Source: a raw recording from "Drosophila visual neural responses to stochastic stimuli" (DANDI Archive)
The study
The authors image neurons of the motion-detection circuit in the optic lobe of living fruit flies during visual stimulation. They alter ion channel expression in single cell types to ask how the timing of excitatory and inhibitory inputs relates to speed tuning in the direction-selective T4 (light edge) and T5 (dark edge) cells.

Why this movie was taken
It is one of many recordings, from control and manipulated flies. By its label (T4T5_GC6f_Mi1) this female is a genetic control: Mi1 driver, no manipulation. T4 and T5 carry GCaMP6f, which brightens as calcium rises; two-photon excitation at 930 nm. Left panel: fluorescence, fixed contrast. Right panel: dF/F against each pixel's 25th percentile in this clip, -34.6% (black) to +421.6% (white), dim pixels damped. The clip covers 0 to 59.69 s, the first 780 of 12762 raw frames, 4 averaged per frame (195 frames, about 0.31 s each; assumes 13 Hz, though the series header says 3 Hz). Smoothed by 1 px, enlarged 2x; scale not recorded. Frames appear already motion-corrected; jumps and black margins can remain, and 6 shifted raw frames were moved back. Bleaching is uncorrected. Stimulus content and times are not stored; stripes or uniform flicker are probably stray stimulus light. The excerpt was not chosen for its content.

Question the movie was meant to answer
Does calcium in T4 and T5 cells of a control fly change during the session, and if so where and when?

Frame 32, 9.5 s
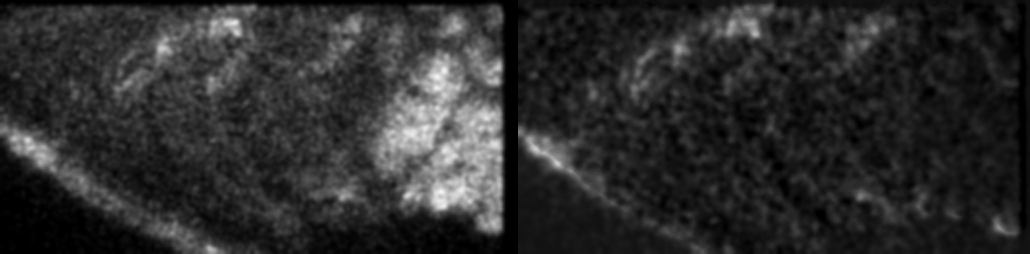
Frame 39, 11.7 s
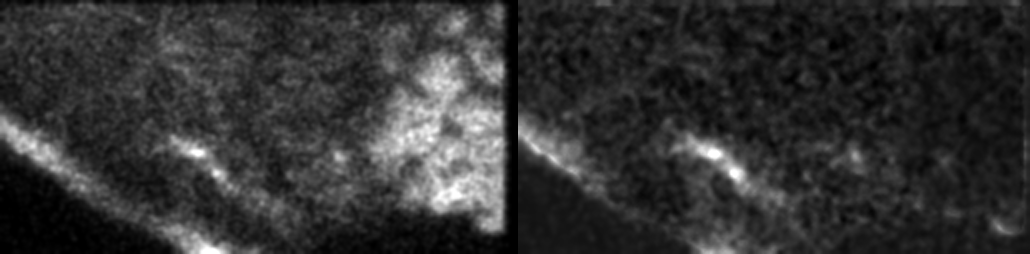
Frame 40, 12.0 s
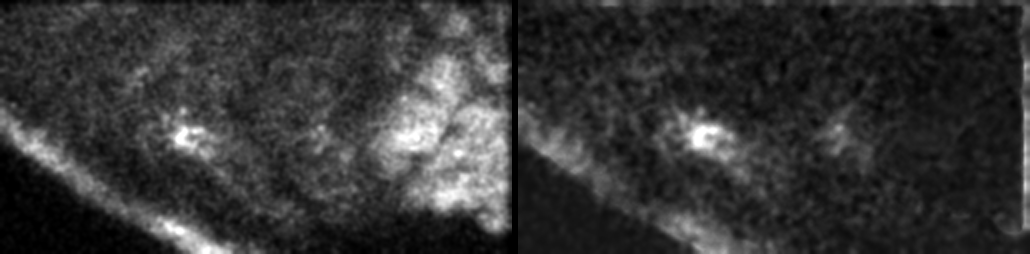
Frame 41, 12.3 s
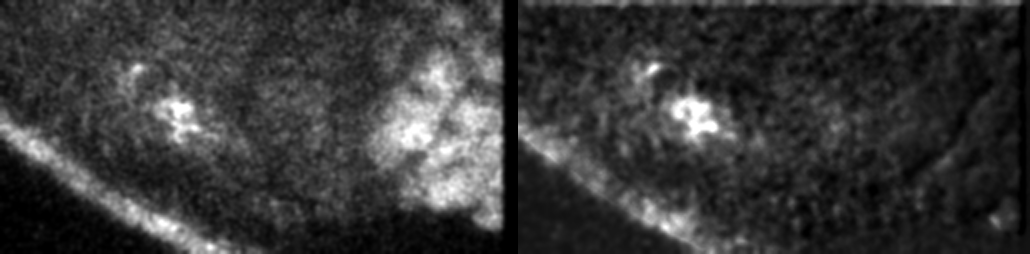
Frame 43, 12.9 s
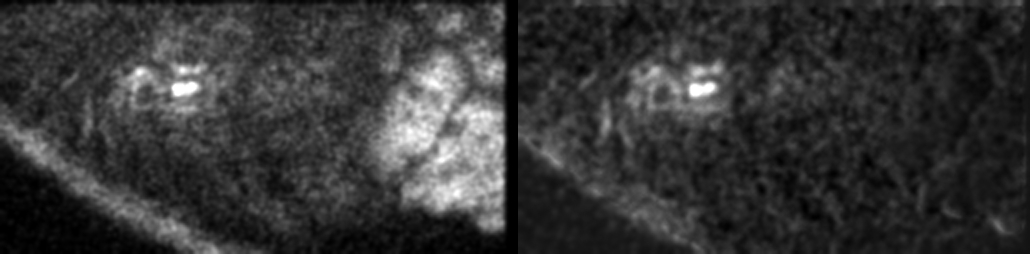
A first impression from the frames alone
The band is recruited in the same order in every bright bout, although the terminal sweep reverses. In bout one the band brightens in its middle (8.3 s), then at its far end (9.5-10.2 s), then at its lower end beside the gap (11.7-12.3 s). Bout three has the same order: middle at 32.0-32.3 s, far end at 33.5-33.8 s, lower end at 34.5-34.8 s. Bout five does too: middle at 57.5-57.8 s, far end at 58.8-59.4 s, lower end starting at 59.7 s. The terminals run outward from the gap in bouts one and five but toward it in bout three. Band and strip therefore run opposite ways in two bouts and the same way in one. A fixed map, even one inverted by the inner chiasm, should keep their relation constant when an edge reverses along one axis. This weakens note 13's reading of a 'matched order'. Possible explanations are edges that do not differ by 180 degrees, a slanted plane in which band and strips sample different visual axes, a spreading ON response in the band that is not set by edge position, or several stimulus components within one bout.

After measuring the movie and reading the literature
Lower dendrite band reverses with the terminals
In one fly's motion-detecting cells, activity in the lower part of the presumed dendrite band flips direction when the nerve-terminal sweep flips, as a fixed map of visual space predicts; the outer part is ambiguous because it lights up twice in one of the two stimuli.

The decisive test, latency profiles averaged over many cycles and checked against a stimulus log, could not be run. What follows rests on one direction pair in one fly, with partial support from others.

T4 cells receive input in the medulla and send terminals to the lobula plate. If both ends carry a map of visual space, reversing a moving edge should reverse the order of activity at both. The first reader thought the terminals reversed but the presumed dendrite band did not.

The coarse order is there: middle, far end, then the end near the gap, in bouts 1 and 3 and as far as the clip goes in bout 5. The terminal sweep reverses in 4 of 4 bouts measured. But bout 5 is bout 1 again, 48 s later and cut off, so there are two stimuli.

Within the lower band the direction does flip. In bout 1 activity runs from the gap inward, 11.95 to 12.45 s; in bout 3 toward the gap, 34.16 to 34.44 s. The sign held in 27 of 27 analysis settings for each bout, with or without background subtraction. Latencies of the two bouts sum to 46.55 +/- 0.10 s there and 46.41 +/- 0.16 s along the strip, so band and strip keep their relation.

The outer band does not decide. It lights twice in bout 1: early, in bout 3's order (r +0.82), and late, in the reverse order (r -0.82). Both fits are equally tight. Which pass pairs with bout 3 is unknown, and the early pass remains unexplained.

Of four other flies whose band I measured, one reverses clearly (rec_15982370), one weakly, and two could not be ordered; one of those leaned to the same order in one measurement. OFF bouts in two other movies also correlate in the wrong direction for a simple reversal.

Could the processing cause this? Each picture is one plane, not a projection. Four-frame averaging blurs timing: the bout 3 lower-band shift (0.24 s) is below one frame and rests on relative amplitudes, though averaging should not flip its sign. Excerpting removes bout 5's late pass, so it cannot replicate; its truncated slope came out opposite to bout 1. Tissue shifts were registered.

Seen: the timings. Inferred: opposite edges, lobula plate layers and T4 dendrites. The source paper could not be opened. Nearest is PMC8769539; ordinary retinotopy covers the lower band, and a broken map is not supported.

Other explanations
1. Spreading band response not set by edge position: under 5% for the lower band, about 15% for the outer band's early pass. For: early pass has bout 3's order (r +0.82). Against: lower-band reversal.
2. Edges not 180 degrees apart: about 15%. For: early pass has no clear reversed partner; slopes not -1. Against: near-constant sums, adjacent-strip activation.
3. Several components within one bout (screen sections, reflection, another part of the field): about 50% as the cause of the EARLY pass. For: background light pauses near 10-11 s in bout 1. Untested without a log.
4. Slanted section through a two-dimensional map: probably contributes to middle-first starts and the different outer-band sum, about 40%. A fixed map alone does not break the reversal rule for truly reversed edges.
5. Motion, stray light, bleaching: under 5% for the lower-band sign. Registered; unchanged after background subtraction.
6. The band is not T4 medulla dendrites: about 15%. It brightens in ON bouts and barely in bouts 2 and 4, which fits T4.

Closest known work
Nearest: PMC8769539 (Henning 2022; passages read): GCaMP6f in T4/T5 terminals, ON and OFF edges in eight directions, retinotopic tuning maps. Same: retinotopic terminals, adjacent layers with opposite tuning. Differs: terminals only, no band-to-strip latency. Left as new: only a descriptive one-fly latency comparison that the known map predicts.
PMC6797552 (second optic chiasm; passages read): anteroposterior inversion between medulla and lobula, by EM. Differs: no activity.
PMC7069908 (review; passages read): T4 ON, T5 OFF, four layers for four directions.
PMC5047565 (passages read): lobula plate maps for cardinal and diagonal motion; no dendrite timing.
PMC12724164 (preprint; passages read): T4 dendrites in medulla layer 10, retinotopic neuropils; morphology only.
PMC13211874 (passages read): T4/T5 calcium with C2/C3 blocked; no sweep along a dendrite band.

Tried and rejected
One centroid per whole bout: mixes two passes (r -0.13). Matching band to strip by best trace correlation: lower band matches similar strip positions in both bouts (x=146 to 145 and 135; x=162 to 140 and 124; x=194 to 109 and 104 px); outer matches were ambiguous. Bout 1 fit over x 60-202 gives only -1.6 ms/px because the outer late pass runs the other way; bout 3 over x 100-202 gives +1.4. Pixelwise, early pass against bout 3 for band x<90 gives r +0.65, late pass -0.59. Whole-image b1/b3 latency correlation in other movies: beyond the null in the main movie (-0.60), other4 (-0.62) and weakly other3 (-0.25); within it in other2 and other6; positive in other5 (+0.35). OFF bouts b2/b4: main -0.38, other2 -0.18, but other4 +0.23 and other5 +0.17, which go against a simple reversal there. Not run: raw-rate latencies and trial averages, because the raw frames and stimulus log were not available.

